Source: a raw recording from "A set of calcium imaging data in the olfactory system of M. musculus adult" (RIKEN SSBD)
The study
In vivo two-photon GCaMP imaging of the adult mouse olfactory system (sensory neuron cell bodies, their axon terminals in glomeruli, and mitral/tufted cells), comparing activity during nasal airflow and during odors at several dilutions.

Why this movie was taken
It is one recording of that collection, not chosen for what it shows. A living, tracheotomized mouse expresses the calcium sensor GCaMP3 in mitral/tufted cells; the field is inferred to show their dendrites in glomeruli of the olfactory bulb. Odor: amyl acetate, 1:100 (inferred from file name). Artificial sniffing, one cycle per 0.6 s (inferred). Stimulus times are not recorded; odor onset near 55 s is inferred from sampled trials of the series, and its end is unknown. Both panels show the same 509 x 509 µm field, 1.99 µm per pixel. Left: fluorescence (gray). Right: dF/F against the mean of 48-53 s, 4 µm blur, offset not subtracted: black no change, red +30%, yellow +80%, white +150% or more, blue -25%, cyan -50%. 88 frames, 0.429 s apart, 3-frame running mean, 39.9-77.3 s of an 81 s recording. No motion or bleaching correction; sniffs are not resolved, and fast flicker or banding may be aliasing.

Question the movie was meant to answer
Does mitral/tufted cell calcium change around the presumed odor time, and if so where, when and in which direction?

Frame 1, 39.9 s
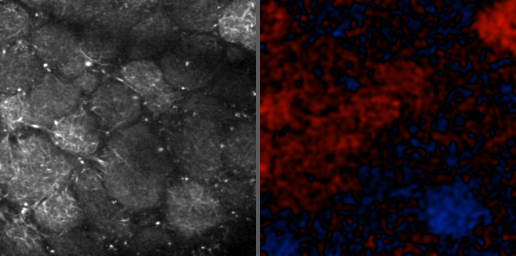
The mitral and tufted cells of this olfactory bulb send apical dendrites into glomeruli, the rounded compartments, many 60-100 µm wide, separated here by darker borders. GCaMP3 brightens when calcium enters these dendrites, so each tuft reports its glomerulus's activity. In the mouse, sensory axons carrying the same odorant receptor converge on a glomerulus and release glutamate onto the tufts, while periglomerular and short-axon cells restrain both axon terminals and tufts. Each glomerulus can therefore be excited or suppressed. Airflow alone can drive this circuit, since many sensory neurons also respond to mechanical stimulation; amyl acetate, presumably near 55 s, will test what odor adds.

About 15 s before that, the tufts are active to different degrees. The brightest glomerulus, at the edge of the field, has calcium above its own 48-53 s level, and a broad group of neighbouring glomeruli is modestly higher. One isolated, well-defined glomerulus is lower. Because these differences follow glomerular outlines in places, they probably reflect separate fluctuations in ongoing or airflow-driven input, although undersampled sniff rhythms or slight focus drift could contribute. The bright resting tufts may hold more sensor or more calcium; fluorescence alone cannot distinguish these. Any odor response must exceed this shifting baseline.

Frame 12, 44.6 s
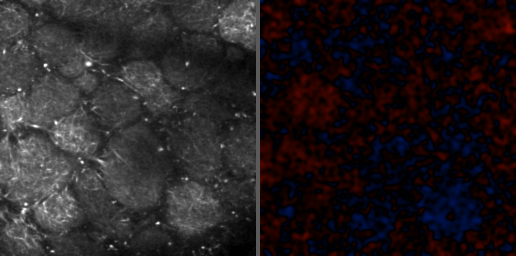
The mitral and tufted dendrites keep fluctuating around baseline without settling into a new state, and no glomerulus begins a sustained response. The broad group of neighbouring glomeruli loses its raised calcium, regains part of it near 41.6 s, and is only faintly above baseline now. The brightest glomerulus, at the edge, also wavers and ends much closer to baseline. The isolated glomerulus that began low recovers within a second, stays near baseline, then dips again, so its earlier low calcium was not steady suppression.

Such brief swings could reflect airflow-driven input, with local inhibition differing between glomeruli. The group's rises recur roughly every 1.5 s, about the beat expected when a 0.6 s sniff is sampled every 0.43 s, so they may be sniff-locked calcium seen through aliasing. Slow focus drift fits less well, because the changes reverse while dendritic texture stays in place. Odor-evoked activity would have to be larger or longer-lasting than this.

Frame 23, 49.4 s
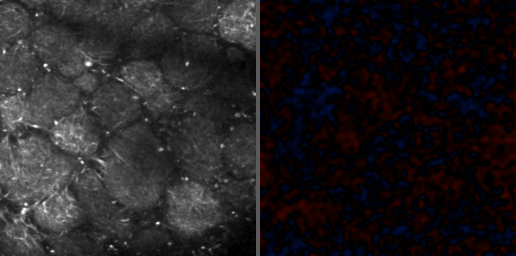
The mitral and tufted tufts are still in their pre-odor state: calcium wavers by a few percent and no change lasts. The isolated glomerulus leaves its dip by 45.5 s. At that moment the large glomerulus at the left edge falls slightly below baseline across most of its area, while the smaller bright one below it does not. By 46.3 s the large one has recovered and its neighbour is modestly raised, fading over the next few seconds. Such opposite changes argue against a field-wide focus shift, but swings this small need not mean separate receptor input or local inhibition.

The left-hand group rises once more at 46.3 s, then dips broadly at 48.5 s and mostly recovers by 49.4 s. Across the field the roughly 1.5 s beat continues beneath these irregular changes, as expected when airflow-driven calcium at each 0.6 s sniff is sampled every 0.43 s. Slower, irregular ongoing activity adds to it. The present quiet is partly built in, because these frames now fall within the 48-53 s reference.

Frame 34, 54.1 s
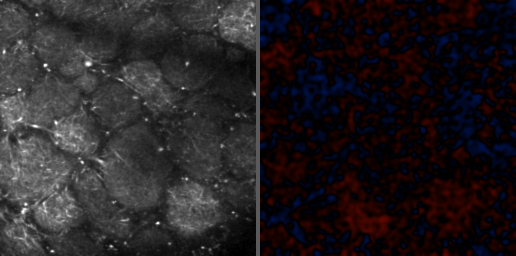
The mitral and tufted dendrites are still in baseline fluctuation, with no odor response yet. The left-hand group of glomeruli dips faintly at 50.2 s, then gains calcium in its upper members at 51.9 s while the tufts below them and the isolated glomerulus fall under baseline. By 52.4 s the rise includes the large left-edge glomerulus, and by 53.2 s it has gone. The isolated glomerulus and the dim tufts between it and the left-hand group are now modestly raised, by about 5%. This is close to the presumed odor time, but no larger than earlier swings.

At 51.9 s, opposite changes lie in bands spanning separate glomeruli. The field is evidently scanned row by row downward: the beat shifts phase down the field by about 0.7 cycle, the shift a 0.6 s rhythm should show within one 0.43 s frame. A shared sniff-driven rise in calcium therefore appears in different rows at different phases, and neighbours can part without separate input or inhibition. This also fits artificial airflow better than breathing movement at another rate. Odor should instead hold particular tufts high or low across several sniffs.

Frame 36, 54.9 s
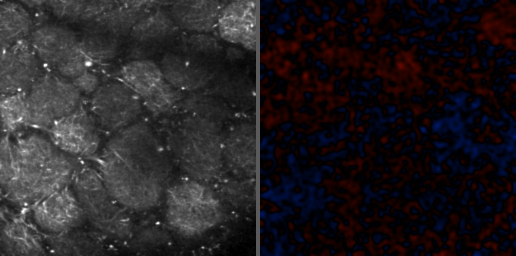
The mitral and tufted dendrites remain in baseline fluctuation at the presumed odor time, with no clear odor response. The modest calcium rise in the isolated glomerulus and the dim tufts beside it fades to near baseline by 54.9 s. Faint increases now appear in the brightest glomerulus at the edge and in a loose band of tufts across the upper field, while the lower part of the large left-edge glomerulus and its smaller bright neighbour fall slightly below baseline. None exceeds earlier swings, and the upper band again crosses glomerular borders, as a shared sniff rhythm or slight tissue movement could produce.

The dim tufts at mid-height on the right stay a little low throughout and dip slightly further. That could reflect local inhibition or weaker airflow-driven input, but it spans barely more than one sniff, and the running mean makes adjacent frames partly share data. The brightest glomerulus's rise is worth following; it has wavered before without odor.

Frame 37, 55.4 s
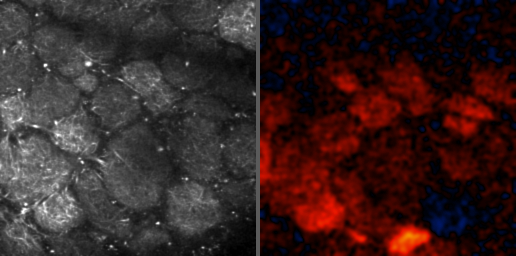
The mitral and tufted cells now begin what is probably the odor response: calcium jumps within one frame step, beyond any earlier swing and largely along glomerular outlines. A previously dim glomerulus at the lower edge rises most, to roughly +45%, and its tuft becomes easier to see. The small bright glomerulus below the large left-edge one rises by about a quarter, and several mid-field tufts rise modestly. The dim right-hand tufts reverse their dip, so it was not lasting suppression.

Such differences fit glutamate from sensory axons whose receptors respond to amyl acetate to different degrees. The isolated glomerulus instead is a few percent below baseline in places beside the strongest responder, but that is no larger than its sniff-linked swings and does not yet show inhibition.

The brightest glomerulus loses its slight rise. The quiet upper field may not be unresponsive: with rows scanned downward, it was probably sampled before onset. Scan order cannot explain everything, since the bottom-left corner glomerulus, on the same rows as the lower-edge one, has barely risen. The running mean blurs exact timing.

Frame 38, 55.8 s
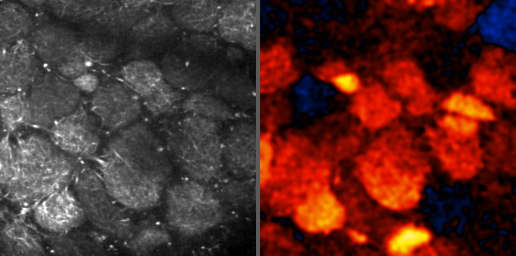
The mitral and tufted cells' odor response spreads and strengthens, now clearly in both directions. The glomerulus at the lower edge passes +80%. The small bright one below the large left-edge glomerulus, a small round one in the upper left-centre, and two adjacent tufts on the right, divided by a thin border, rise by roughly half or more. The large central glomerulus, barely changed before, joins them, more strongly in its lower part. Graded glutamate input from receptors with different amyl acetate sensitivity would explain this, though the running mean exaggerates gradual growth.

Meanwhile the brightest glomerulus, at the upper corner, and a dim one in the upper left fall below baseline across much of their areas, beside rising neighbours. This fits lateral inhibition or odor-reduced airflow drive better than a field-wide focus shift. The isolated glomerulus stays low mainly in its upper part. Some upper tufts now respond, so later sampling may explain part of their earlier quiet.

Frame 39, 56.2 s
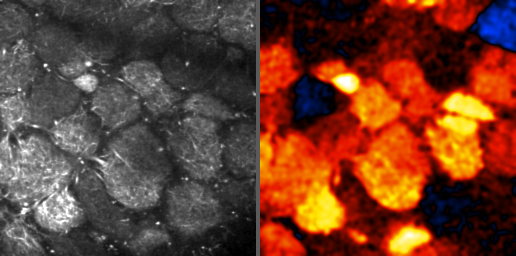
The mitral and tufted cells' odor response is still building, in both directions. The two adjacent right-hand tufts climb from about +50% to beyond +80%, and the glomerulus continuous with the lower one now rises strongly too, in patches that probably reflect unequal recruitment of individual dendrites. The small round upper-left-centre glomerulus overtakes all the others, to about +140%. The lower-edge glomerulus, first to respond, rises to about +115%, but its increment is shrinking. Its lead is not only a scan effect, because the bottom-left corner glomerulus on the same rows is just reaching about +35%; faster or stronger receptor drive is likely, and sensor saturation could still flatten its peak.

The brightest corner glomerulus falls further, to about -20%, with a sharp border, and the dim upper-left one is slightly low almost throughout. Growth alongside excitation strengthens the case for odor-driven suppression, though lateral inhibition and lost airflow drive remain indistinguishable. The isolated glomerulus is only barely low. A dim upper-right tuft remains near baseline between responders, so activity is not simply spilling across borders.

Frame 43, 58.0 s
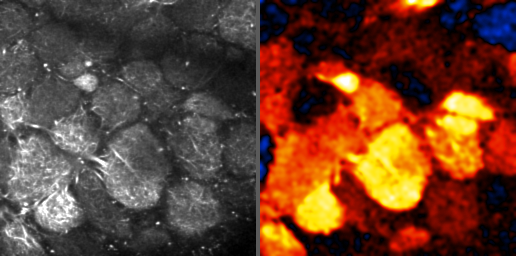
The mitral and tufted cells' odor response now diverges in time: some tufts sustain high calcium while others fall back. The large central glomerulus fills in from its lower part, reaches about +100% at 57.1 s and stays near +90%. The bottom-left corner glomerulus also climbs, while the small round one and the paired right-hand tufts stay high, the lower pair member weakening mainly in its patchy lower part. By contrast, the first responder at the lower edge drops to roughly +30%, arguing against sensor saturation as the main cause of its slowing rise. The elongated upper-centre glomerulus falls from about +30% to baseline by 57.5 s, and the upper right-edge one returns near baseline.

Differing receptor drive and adaptation, plus delayed local inhibition, could produce this split. Suppression also weakens: the corner glomerulus is lowest at 56.7 s, about -25%, then partly recovers, and the dim upper-left one nears baseline. The isolated glomerulus becomes raised by about 15%, so it was not suppressed by odor.

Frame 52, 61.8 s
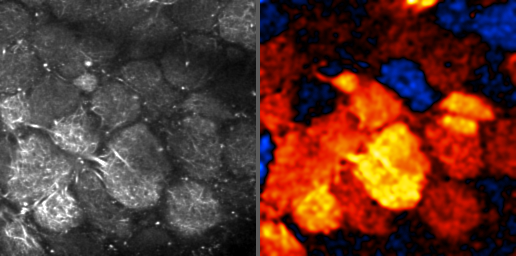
The mitral and tufted cells' odor response is now waning in many glomeruli while suppression develops in others. The elongated upper-centre glomerulus, about +30% early in the response, drops below baseline across its whole outline by 58.8 s, eases slightly, then deepens to about -13%. Excitation followed by suppression suggests brief receptor drive overtaken by delayed local inhibition, though lost airflow drive is possible. The corner glomerulus stays low too, wavering between roughly -10% and -17%, about half its deepest fall.

The first responder is within about 10% of baseline by 58.8 s and reaches it a second later. The small round glomerulus and right-hand pair decline over seconds, probably slower than GCaMP3 decay alone, and the pair's patchy lower part falls to about +30%. Receptor adaptation or presynaptic inhibition of sensory axons could cause this. The large central glomerulus weakens only modestly, staying near +80%, and the isolated glomerulus remains raised by about 15-20%, so uniform bleaching cannot explain the pattern, and odor is probably still driving part of the field.

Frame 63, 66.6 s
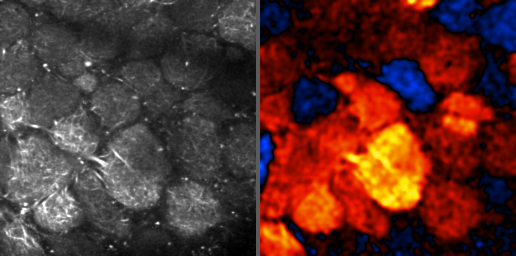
The mitral and tufted cells now divide into a persistent and a fading group. The large central glomerulus still holds near +70%, about 11 s after onset, having lost little since 61.8 s, while the small round one, the right-hand pair and the small bright glomerulus below the large left-edge one keep declining. In the pair, the upper member loses more than the lower band, and the patchy tuft beneath falls from about +30% to +15%. That sharp boundary makes me less sure of my earlier reading of unequally recruited dendrites; the band and patches may belong to different glomeruli.

Suppression does not fade in step. The elongated glomerulus holds near -15%, and the dim upper-left one, near baseline around 64 s, dips again by about 6% and stays low. If odor continues, adaptation or presynaptic inhibition probably weakens some inputs more than others. If it has ended, the central tuft must have unusually persistent drive or slow calcium clearance; this stretch alone cannot decide.

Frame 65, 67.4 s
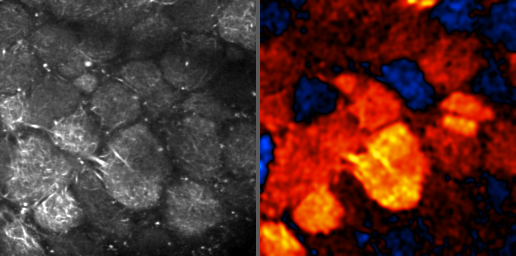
The mitral and tufted cells in the lower field lose odor-period calcium abruptly, within about a sniff and a half. The dim tuft between the small bright glomerulus and the large central one falls from about +25% to +6%, and the isolated glomerulus from about +18% to +6%, most of it in the last frame step. Meanwhile the patchy tuft beneath the right-hand pair and the one at the right edge keep small gains of a few percent.

The losers share one horizontal band, so row-by-row sampling of a shared sniff rhythm could contribute. The drops are, however, at least twice any downward step these tufts made during the preceding seconds, and in two repeat trials the same two tufts fall at nearly this time. An abrupt loss of drive, or new inhibition, is therefore likelier; because rows are scanned downward, the lowest tufts would show it first.

The large central glomerulus weakens slightly, to about +60%. The elongated glomerulus and the corner one ease slightly but remain below baseline, a recovery too small to show suppression ending.

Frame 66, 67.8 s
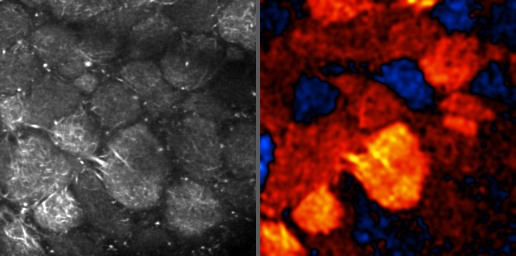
The mitral and tufted cells' abrupt change spreads from the lower field to the middle and upper glomeruli, in opposite directions. The mid-field glomerulus bordering the large central one, the small round one and the right-hand pair all fall by 13-18% in one frame step, the pair to roughly +20-35%. The patchy tuft and the right-edge one lose more than their earlier gains. The dim tuft beside the small bright glomerulus is now at baseline, and the isolated glomerulus does not regain its loss. The large upper-right glomerulus rises to about +30%, and tufts along the top edge gain too.

Most of these steps are well beyond the swings of the preceding seconds, and the lower tufts' losses are not reversing as a sniff beat would. A change in sensory drive, possibly the end of odor, is therefore likelier than a different sniff phase, with row-by-row scanning and the running mean staggering its appearance. Upper tufts could gain by release from inhibition or by receptor input of their own.

The elongated and dim upper-left glomeruli stay suppressed beside neighbours that change. The central glomerulus continues its decline, to just above +50%, but has not yet dropped sharply.

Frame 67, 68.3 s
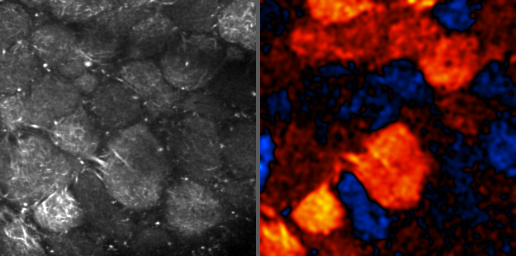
The large central glomerulus's mitral and tufted dendrites now lose calcium quickly, from just above +50% to roughly +37% in one frame step. Its neighbours on the left and the right-hand pair also fall, and the mid-field glomerulus bordering it drops slightly below baseline. The upper tufts rise meanwhile, the upper-right one staying above +30%.

A row-sampled sniff rhythm cannot be the main cause. The small bright glomerulus, level with the central one's lower part, gains about 10%, while the dim tuft between them falls below baseline across its outline. That split favours glomerulus-specific loss of sensory drive or local inhibition. Odor ending is a good candidate: two repeat trials reorganize in the same way, and the interval from onset, about 12 s, agrees within about a quarter of a second, as a timed stimulus would produce. The still-active tufts show that not all drive has gone.

The brightest corner glomerulus, low since odor onset, switches to slightly above baseline, and the dim upper-left one returns toward it as its neighbours fall. Weakening lateral inhibition, or returning airflow drive, could explain both.

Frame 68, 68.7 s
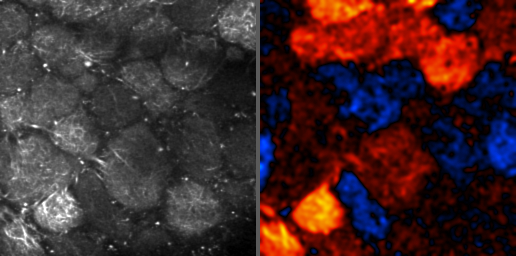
The large central glomerulus's mitral and tufted dendrites keep losing calcium, from roughly +37% to about +12%, the whole tuft fading together while its texture stays in place. Since the running mean spreads an abrupt change over about three frames, the underlying fall was probably faster than it looks. Calcium can evidently leave these dendrites within about a second, which counts against the slow clearance I suggested at 66.6 s; the long plateau was more likely maintained by continuing input.

Odor ending, or sudden local inhibition, could have removed that input. The small bright glomerulus at much the same level still holds near +60%, so a shared sniff phase does not readily explain the loss. The mid-field glomerulus bordering the central one sinks further below baseline, and the one on its right turns low in patches, perhaps through inhibition or reduced airflow drive. Upper tufts hold or slightly extend their gains, and the corner glomerulus stays above baseline, so the new pattern is outlasting a single sniff.

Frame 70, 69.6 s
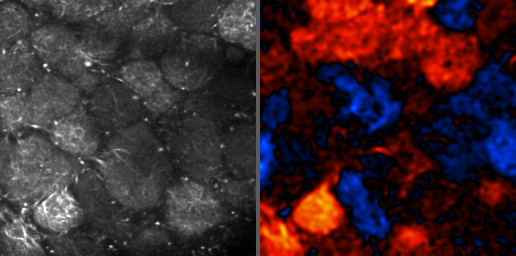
The large central glomerulus's mitral and tufted dendrites do not recover: their calcium settles from about +12% to near baseline, patchily below it on the left. The loss has now lasted through two sniff cycles, so a passing swing is unlikely and real withdrawal of input, or new inhibition, is favoured. One curved dendrite stands out as still raised, but the thin line beside a dip could equally come from slight tissue movement.

The lower-edge glomerulus that responded first now rises again, faintly at 69.1 s and to roughly +30% by 69.6 s, while the isolated one beside it stays near baseline. The rise is several times larger than any sniff-linked swing seen here, so it may be rebound from inhibition or an odor-offset response. The tufts right of the central glomerulus sink below baseline more uniformly, as lingering inhibition or reduced airflow drive could produce.

The small bright glomerulus holds near +55%, so odor offset alone would have to leave it with unusually lasting activity.

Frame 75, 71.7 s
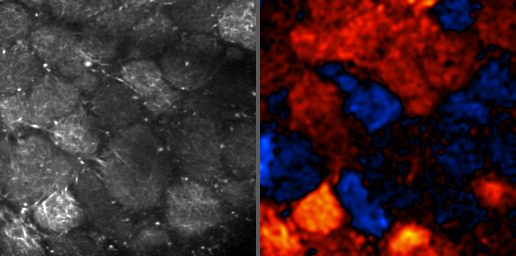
The mitral and tufted cells move further into a second pattern, probably following odor offset. The first responder, at the lower edge, climbs over about four sniff cycles from roughly +30% to +60%, a little more in its centre, so its renewed rise is no brief swing. It had rested near baseline from about 60 s, so release from inhibition that had offset its airflow-driven input is plausible; a delayed offset response in its sensory axons is another possibility. Offset-driven calcium rises are known in neurons around mouse glomeruli, with isoamyl acetate among the odors (PMC3578271). The isolated neighbour stays near baseline, arguing against a broad focus change.

The elongated glomerulus, about -15% earlier, now rises to about +15% across its outline, and the corner one stays modestly raised. Though both waver, this suggests their inhibition has lifted or airflow drive has returned. The large left-edge glomerulus instead sinks below baseline by 71.3 s, and the mid-field one stays near -10%, so inhibition or reduced drive persists selectively.

The large central tuft remains near baseline, strengthening the case that its input was withdrawn. The small bright glomerulus nevertheless stays near +45%, leaving odor offset unproven.

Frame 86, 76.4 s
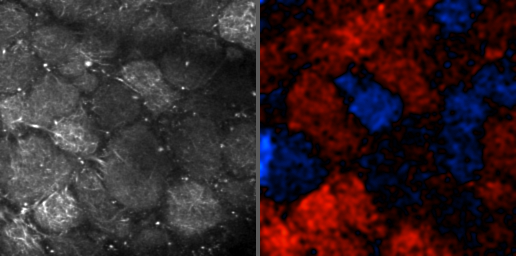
The mitral and tufted cells now leave the second pattern: its excitation decays over seconds, but its low-calcium tufts recover selectively. The first responder falls gradually from about +60% to roughly +25%, so its renewed activity was a transient, as rebound or an offset response would be. The small bright glomerulus also weakens, to about +25%, and the raised upper tufts fade, consistent with slowly waning input after odor, though still not proof of offset.

The dim tuft between the small bright glomerulus and the large central one does the opposite: low since 68.3 s, it nears baseline by 74.7 s and reaches about +15% by 76.4 s, its dendrites becoming easier to see. Inhibition may be lifting as its excited neighbour declines, or its own input returning; a local focus change could contribute, although a similar late upturn occurs in two repeat trials.

The mid-field and large left-edge glomeruli stay low, and the tufts right of the central one become more uniformly so. Recovery is therefore glomerulus-specific, and the bulb has not returned to its pre-odor state.

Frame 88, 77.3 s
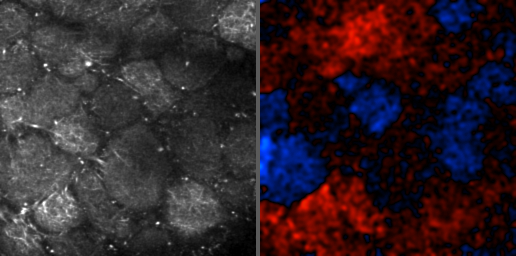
The mitral and tufted cells' second pattern keeps winding down, with excitation fading faster than suppression lifts. The first responder at the lower edge drops from roughly +25% to only about +10% by 76.9 s and stays there, while the isolated glomerulus level with it rises slightly. That contrast suggests its rebound or offset drive is ending, rather than a shared sniff phase alone. The small bright glomerulus and the dim tuft beside it weaken but stay raised, near +15%.

The elongated glomerulus and the mid-height tufts on the left slip back toward baseline, the large left-edge glomerulus deepens and the one above it turns low, while upper tufts gain. This banded split probably includes another row-sampled sniff swing, and the last frame, averaged over fewer frames, shows such swings more strongly, so not all of it need be new inhibition.

The mid-field glomerulus and the tufts right of the central one stay low, near -10%. About 22 s after onset, inhibition or reduced airflow drive probably persists locally, and the bulb still lacks its pre-odor pattern.

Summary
Mitral and tufted cells send dendritic tufts into glomeruli, where sensory axons excite them with glutamate and local interneurons restrain them. GCaMP3 reports the resulting calcium.

From 39.9 to 54.9 s, tufts fluctuated by a few percent around baseline, often in bands crossing glomeruli. Much of this was a 1.5 s beat whose phase shifts down the field, as expected for a 0.6 s sniff rhythm scanned row by row. At 55.4 s, calcium rose abruptly along glomerular outlines, led by a lower-edge glomerulus (about +45%, then +115% at 56.2 s). By 55.8-56.7 s others joined while the bright corner glomerulus fell to about -25%. Responses then diverged: the first responder returned to baseline by about 60 s, the elongated glomerulus switched from +30% to about -15%, and the large central one peaked near +100% and declined slowly to just above +50% at 67.8 s.

From 67.4 to 68.7 s the pattern reorganized. Lower tufts fell first, then mid-field ones, and central calcium collapsed to about +12%, while upper tufts rose and the corner glomerulus recovered. The first responder rose again from 69.1 s, reached about +60% by 71.7 s, then faded. At 77.3 s, selective low calcium remained. Receptor tuning, adaptation and inhibition could produce this sequence.

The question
The movie answers partly. Calcium clearly changes close to the presumed odor time: 54.9 s shows none beyond baseline swings, and 55.4-56.2 s show glomerulus-specific changes in both directions. Rises occur in the lower-edge, small bright, small round, central and right-hand paired glomeruli; falls in the corner one, weakly in the upper-left one, and later in the elongated one (61.8 s). A second reorganization occurs at 67.4-68.7 s, with changes persisting to 77.3 s. Size, borders and duration argue against aliasing or focus drift alone. Two repeat trials of the same field show the same sequence, with the interval of about 12 s between the two transitions agreeing within about a quarter of a second, so both are probably stimulus-timed and the second is probably odor offset. Attribution to amyl acetate remains an inference: valve timing is unrecorded, there is no blank control, and the running mean blurs onset.

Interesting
1. The first responder was active twice, separated by about 9 s near baseline. The second rise may be rebound from inhibition or an odor-offset response; offset responses are known in neurons around mouse glomeruli (PMC3578271). The two phases are clear and recur in the repeats; the mechanism is uncertain. Recording valve timing, varying odor duration and imaging the sensory terminals would test this.

2. The central glomerulus stayed strongly raised for about 11 s, declining slowly, then lost most of its calcium within about a second, while the small bright one stayed active. Continuing input was probably withdrawn or abruptly inhibited; slow clearance is unlikely. Imaging axon terminals and tufts together, with and without GABA-B block, could separate these.

3. The elongated glomerulus went from about +30% to -15%, then to about +15% after the second transition, while mid-field tufts became low after their excitation. This suggests locally timed inhibition, or odor reducing airflow-driven input. I am confident of the sign changes, but not the cause. Comparing odor with airflow stopped or running, using faster imaging and local GABA-A block, would distinguish these.

